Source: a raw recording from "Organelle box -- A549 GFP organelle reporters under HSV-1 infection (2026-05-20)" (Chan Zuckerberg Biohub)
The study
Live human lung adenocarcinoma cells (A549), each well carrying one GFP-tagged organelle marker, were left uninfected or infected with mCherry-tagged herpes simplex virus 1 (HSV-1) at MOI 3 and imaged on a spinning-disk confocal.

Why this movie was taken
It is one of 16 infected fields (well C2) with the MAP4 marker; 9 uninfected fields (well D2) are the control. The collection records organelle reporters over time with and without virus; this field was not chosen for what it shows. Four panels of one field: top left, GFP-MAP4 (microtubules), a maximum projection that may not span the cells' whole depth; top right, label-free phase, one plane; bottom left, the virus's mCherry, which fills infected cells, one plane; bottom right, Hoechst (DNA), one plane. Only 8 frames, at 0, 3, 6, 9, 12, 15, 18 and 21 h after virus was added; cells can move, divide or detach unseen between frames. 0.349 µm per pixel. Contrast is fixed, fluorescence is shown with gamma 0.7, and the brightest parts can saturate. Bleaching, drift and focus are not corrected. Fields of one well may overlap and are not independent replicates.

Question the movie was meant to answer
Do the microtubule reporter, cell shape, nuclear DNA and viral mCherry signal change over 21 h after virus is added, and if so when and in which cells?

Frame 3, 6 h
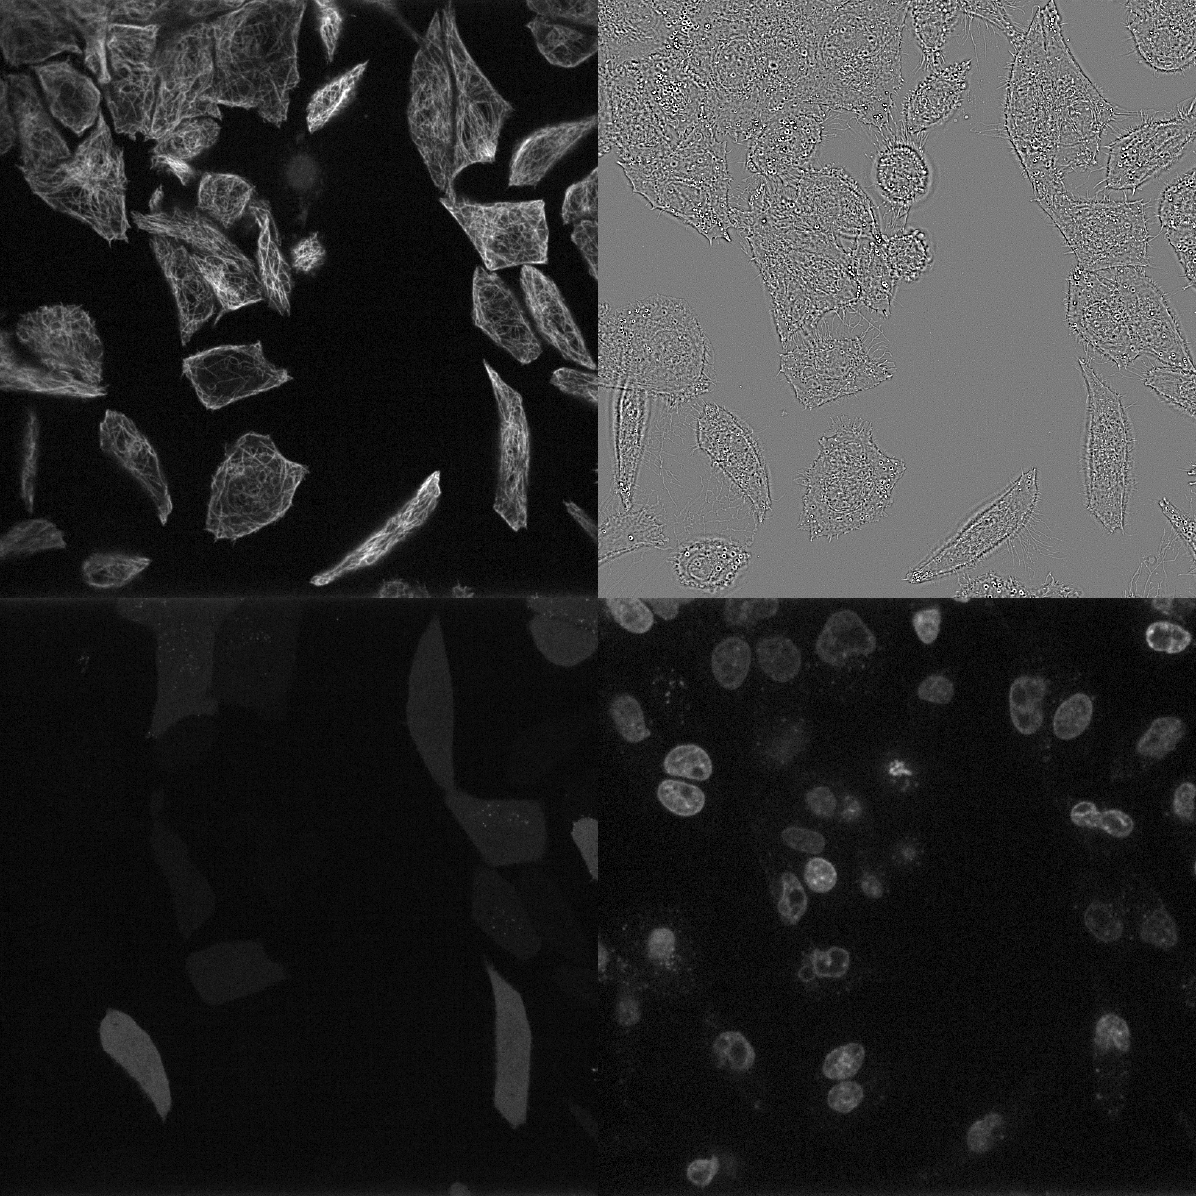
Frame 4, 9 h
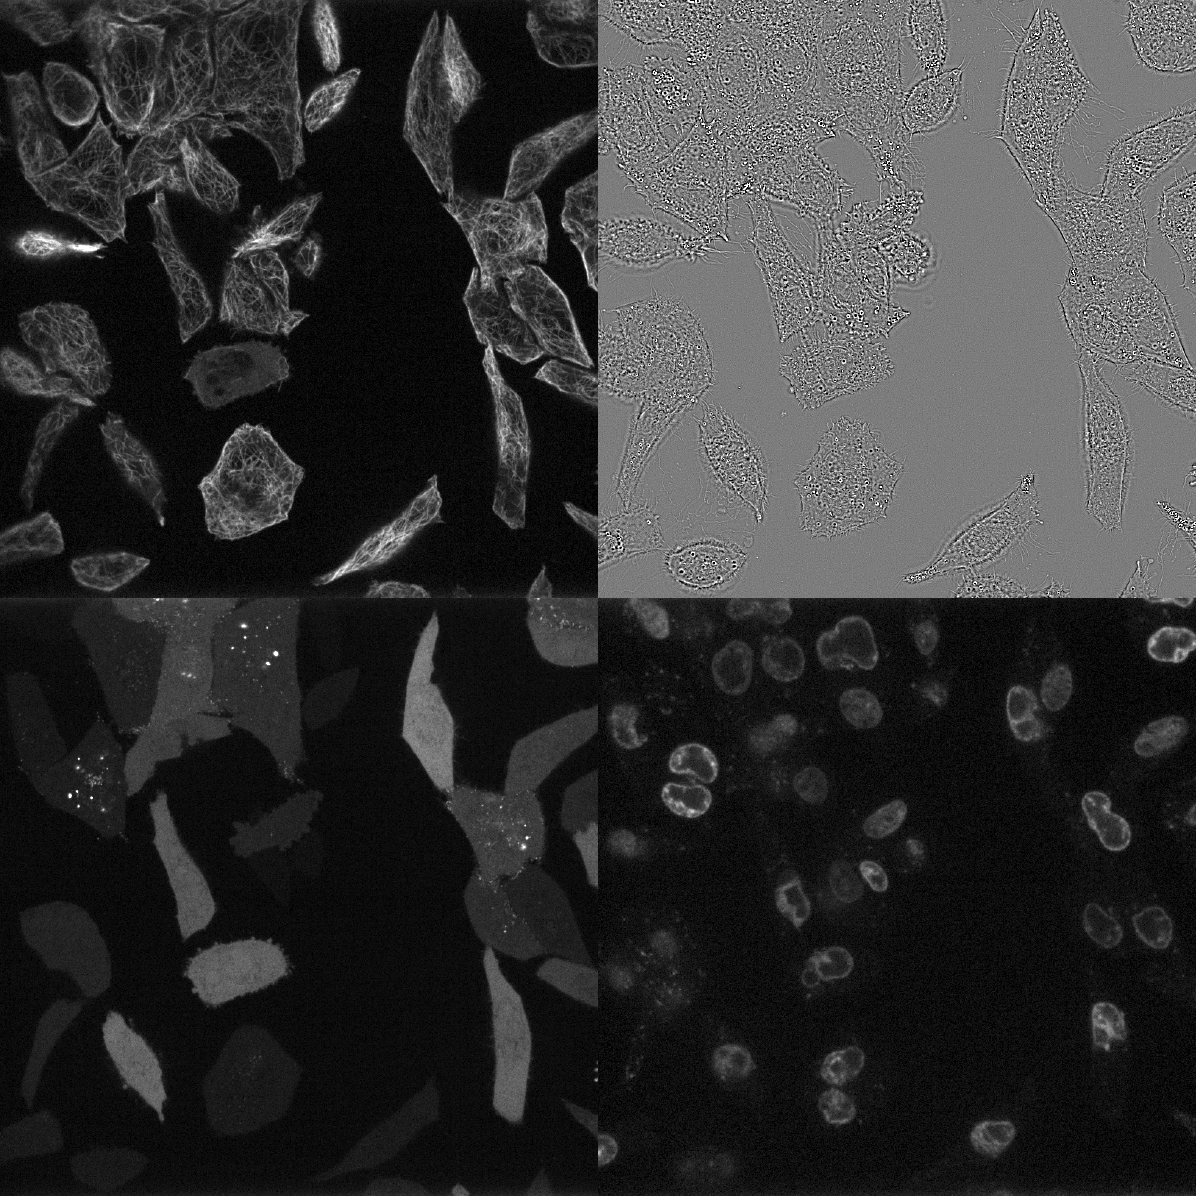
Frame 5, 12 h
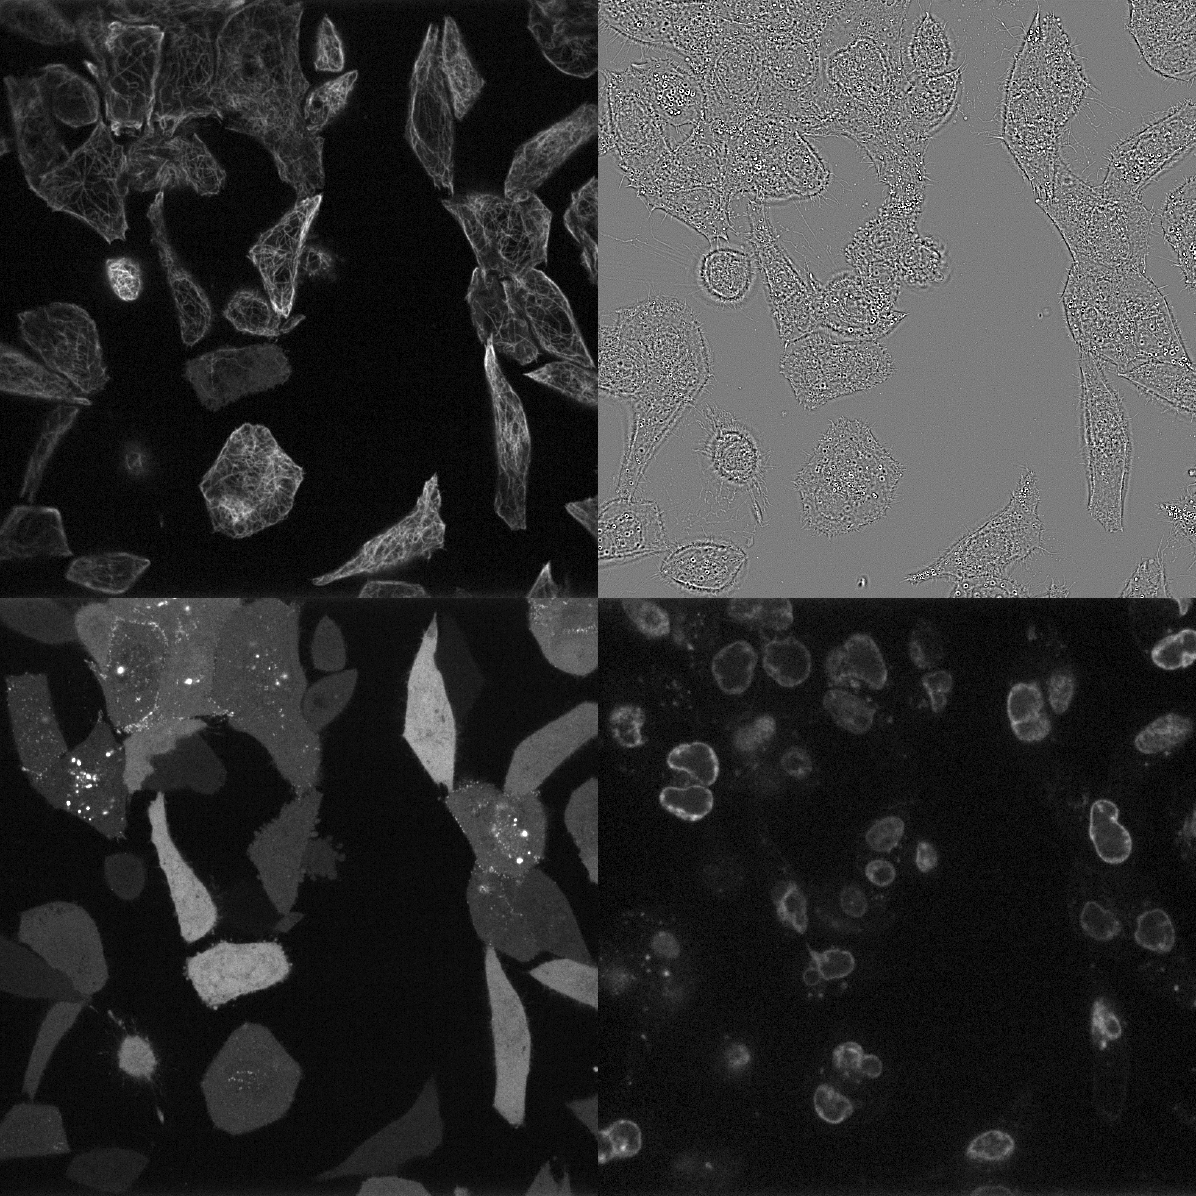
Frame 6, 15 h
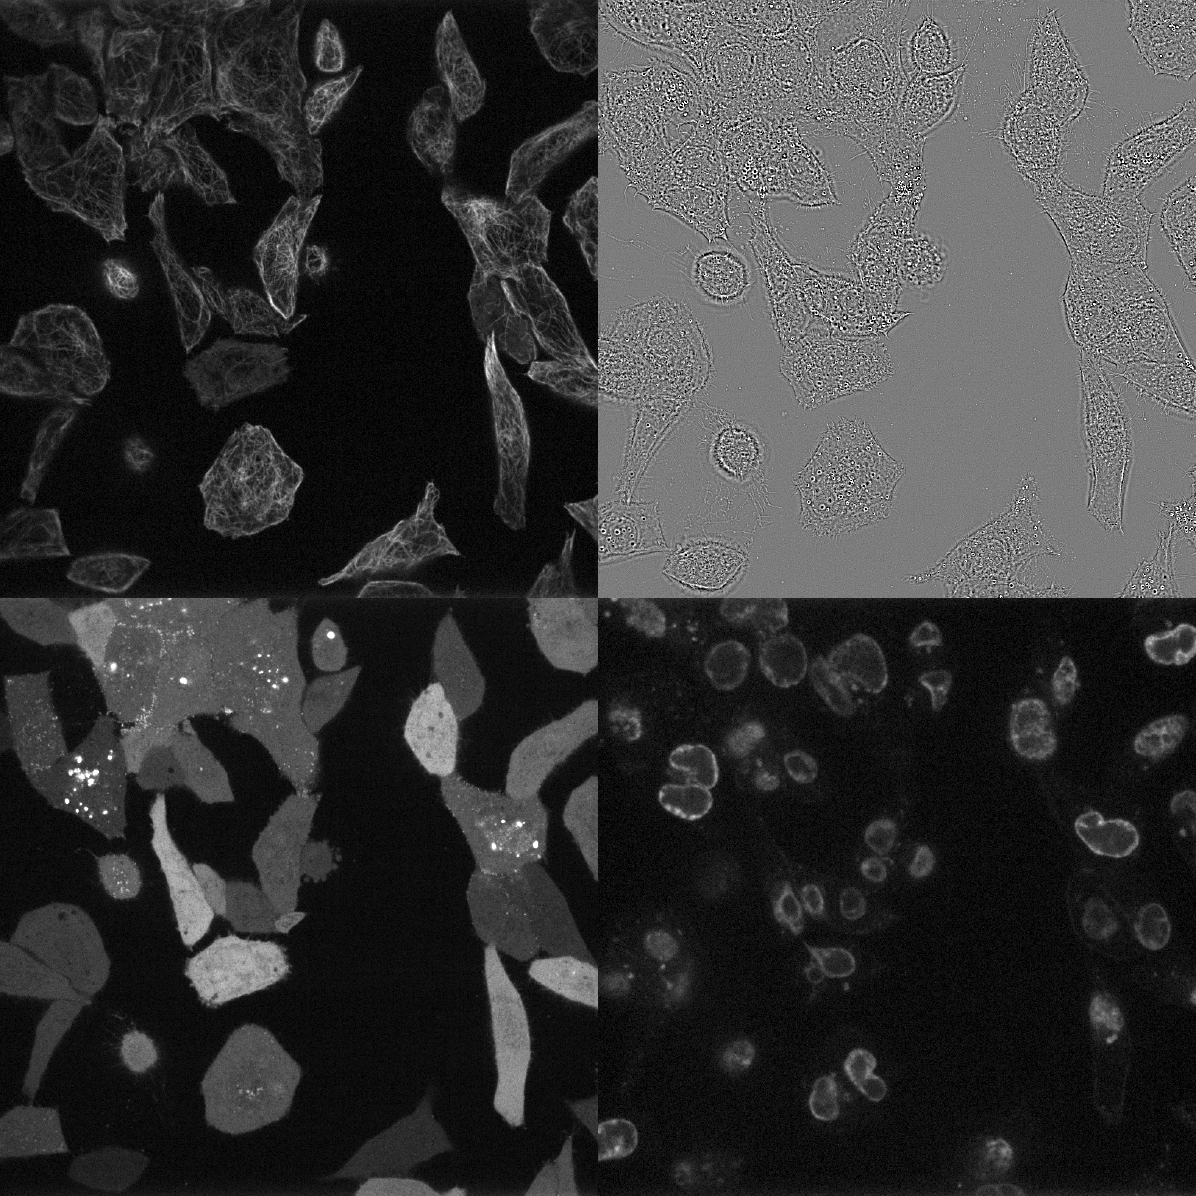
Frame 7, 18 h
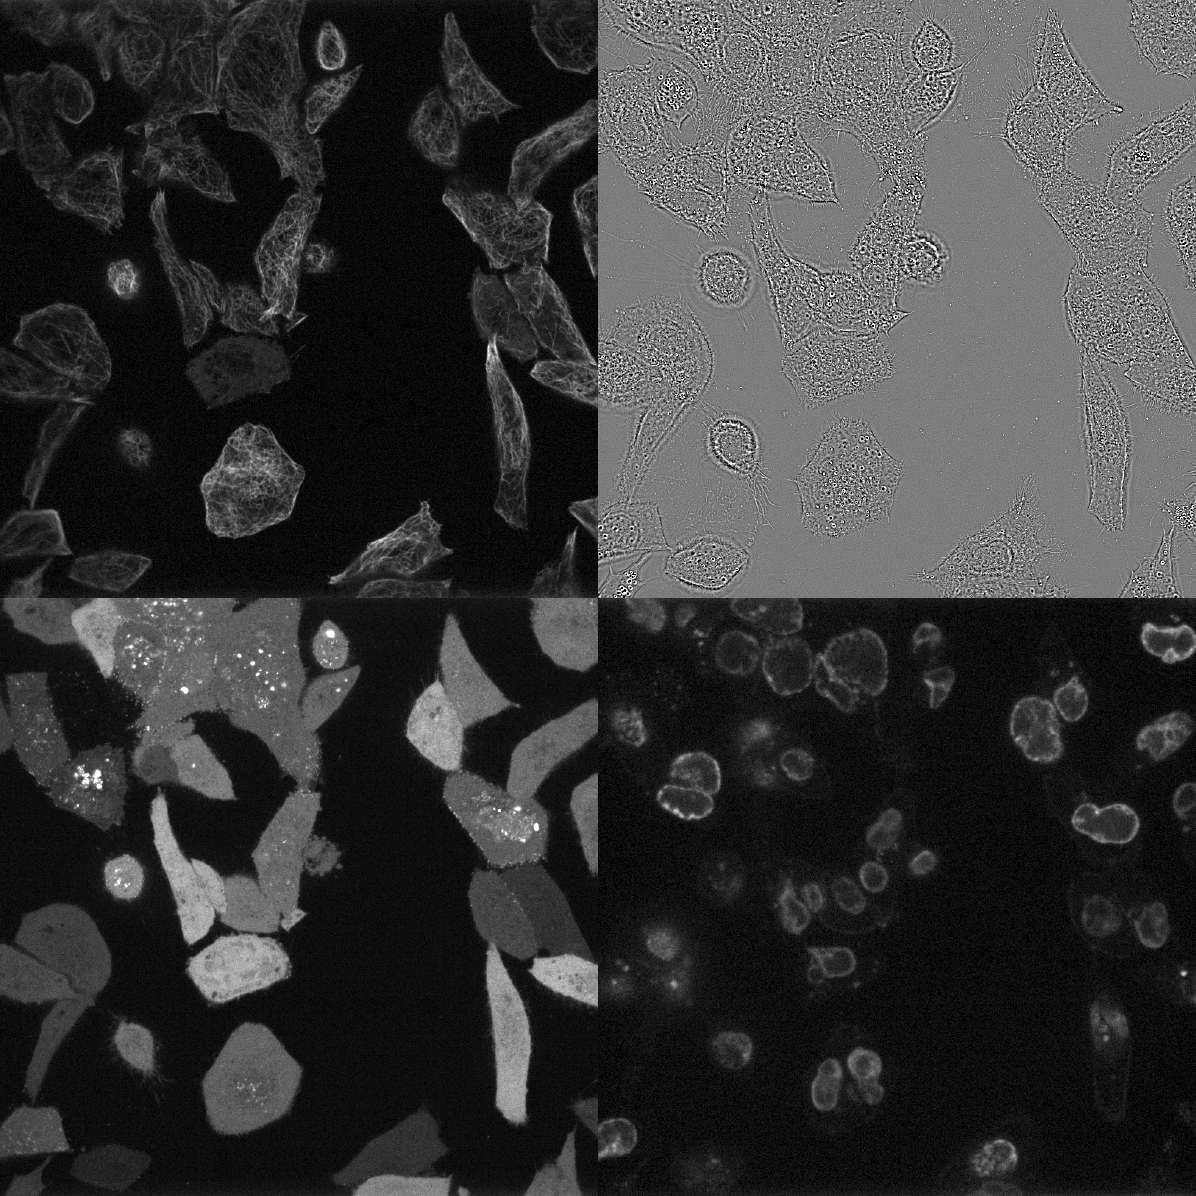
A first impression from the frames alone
Nearly complete loss of MAP4 filaments within one 3 h interval in a cell that stays spread for at least 12 h more. Seen: filaments present at 6 h are almost gone at 9 h, replaced by diffuse GFP. The cell keeps its footprint and edge protrusions to 21 h, apart from a few transient long filaments at 12-15 h. Equally mCherry-rich cells keep dense filaments in the same frames, so a global focus or bleaching effect cannot explain it. Established: ICP0 is reported to disperse microtubules. Inference: this looks like a switch-like event separable from reporter level and from rounding. MAP4 may instead have come off intact microtubules, which would make the reporter misleading here.

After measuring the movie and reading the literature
Few herpes-infected cells lose their microtubule marker pattern
In about six clear cases across three of four herpes-infected views, the marker for internal fibres called microtubules changed from thread-like to a nearly even haze while the cell stayed flat, and most cells with equally strong viral signal kept their threads.

Untested first: there is no tubulin channel, ICP0-null virus, z-stack, finer time step or well-focused sparse control, so cause and mechanism are inference.

Most A549 cells here keep a GFP-MAP4 network through 21 h of HSV-1 infection. The rectangular cell below the island does not. At 6 h it already has only edge bundles and a few curled filaments; at 9 h GFP is a smooth haze outside the nucleus. Filament contrast inside the cell falls from 0.46 to 0.19 and stays at 0.19-0.23. Its footprint holds at 550-582 µm² from 9 to 21 h, with protrusions still present. The observation is confirmed, except that thinning began before the interval.

An imaging fault is unlikely. At 9 h the edge is sharp, neighbours are crisp, nothing saturates, and the mid-cell GFP mean rises. Later the edge softens, so the late frames rest more on the sharp neighbours. A 2 px blur would match the number alone. A maximum projection could hide only filaments outside its slices. The nucleus is in interphase.

It repeats. At 18 h I count six clear spread hazy cells among 144 outlined regions in four infected fields: two here, one in C_2_15 and three in C_2_3. C_2_7 has none clear at that time; one cell there looks hazy at 9-12 h and filamentous later. Neither of two controls shows a clear case, but they are crowded and often defocused. All infected fields share one well.

The best explanation is infection-driven loss of microtubule polymer in some cells. Liu et al. (PMC2882321) reported that ICP0 is needed and sufficient for this in Vero cells and cite older work calling it well established. ICP0 was not measured here. Detachment of MAP4 from surviving microtubules remains possible; the few bright, curled survivors argue for depolymerisation.

What is left as new is narrow. High mCherry is not sufficient: no more than 4 of 36 regions in the top mCherry quartile are clear cases, and an elongated neighbour with matching mCherry (0.19-0.53 against 0.23-0.51) keeps its filaments. But four of six clear cases are in that quartile, so a link with strong infection is likely, and I withdraw the wider claim that reporter level does not predict loss. The overall correlation is near zero (rho 0.05) but the measure is insensitive, because contrast also follows GFP brightness (rho 0.42). 'Switch-like' is not established at 3 h sampling: other cells change gradually or partly. I score this as a live, single-cell case of a known effect. Tubulin imaging every few minutes with an ICP0-null comparison would decide the mechanism.

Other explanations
1. MAP4 released from intact microtubules: not excluded, about 20%. For: smooth cytoplasmic GFP, mid-cell mean rises, cell stays spread. Against: filaments become few and curled rather than uniformly dim; survivors are bright. Both may coexist. 
2. Focus or projected depth: about 4%. Defocus can match the number: blurring a normal cell by 2 px gives 0.184, and the target edge widens late. Against: 3 px edge at 9 h, sharp neighbours, sharp stray filaments inside hazy cells. A maximum projection tends to keep bright filaments, so it could only hide ones outside the projected slices; the missing depth cannot be checked. 
3. Mitosis: about 1%. Interphase rim-stained nucleus, no rounding. 
4. Bleaching or low reporter: not the cause at 6-9 h because the mid-cell mean rises. Across 144 regions, though, ridge contrast correlates with GFP mean (rho 0.42), so dim cells look smoother and low reporter may mimic milder cases. 
5. Dying or leaky cell: about 5%. Against: mCherry is retained to 21 h and the edge is intact. 
6. mCherry bleed-through into GFP: unlikely; bright-mCherry neighbours lack the haze. 
7. Imaging or culture stress without virus: not cleanly excluded.

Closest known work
PMC2882321 (passages opened), Liu et al. 2010, 'ICP0 Dismantles Microtubule Networks in Herpes Simplex Virus-Infected Cells'. Same: HSV-1-infected cells lose microtubule networks; it calls disruption well established, citing Avitabile 1995 (not opened). ICP0-null-infected cells kept networks; ICP0-GFP linear arrays dispersed in 10-20 min live. Different: Vero cells, cycloheximide release, fixed tubulin staining, tubulin in globular bodies. Left as new: A549 cells, GFP-MAP4 followed live in the same cell for 12 h after loss, smooth haze, and only a few cells affected. 
PMC3229508 and PMC6743305 (abstracts only): MAP4 phosphorylation linked to microtubule disruption or dynamics, no HSV. 
PMC7427429 (opening only): VP22 review. 
PMC7694389 (abstract only): pseudorabies US3 alters the cytoskeleton; a candidate alternative effector.

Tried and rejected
Measurements that went against the reading: (a) four of the six clear cases (mCherry 0.51, 0.67, 0.45, 0.38) lie above the top-quartile mark of 0.363 in a check (about 0.04 by a simple binomial, calculated by hand), so my earlier statement that reporter level does not predict loss was too wide and is withdrawn; the other two are at 0.14 and 0.29. (b) Ridge contrast against mCherry over 144 regions: rho 0.05, p 0.52, but this test is insensitive: regions are imperfect and contrast follows GFP brightness (rho 0.42). (c) The disc contrast of the second cell in this field stays at 0.41-0.52; its loss rests on images. (d) C_2_15 contrast rises again to 0.23 at 12 and 18 h as filaments remain. (e) Dense normal networks can score as low as 0.21. (f) The tile index tracks focus in controls (up to all tiles low in blurred frames) and missed the C_2_15 cell, so no infected-versus-control frequency is claimed. A check masks that merged neighbours (target at 3 h, left elongated at 18-21 h) were discarded.

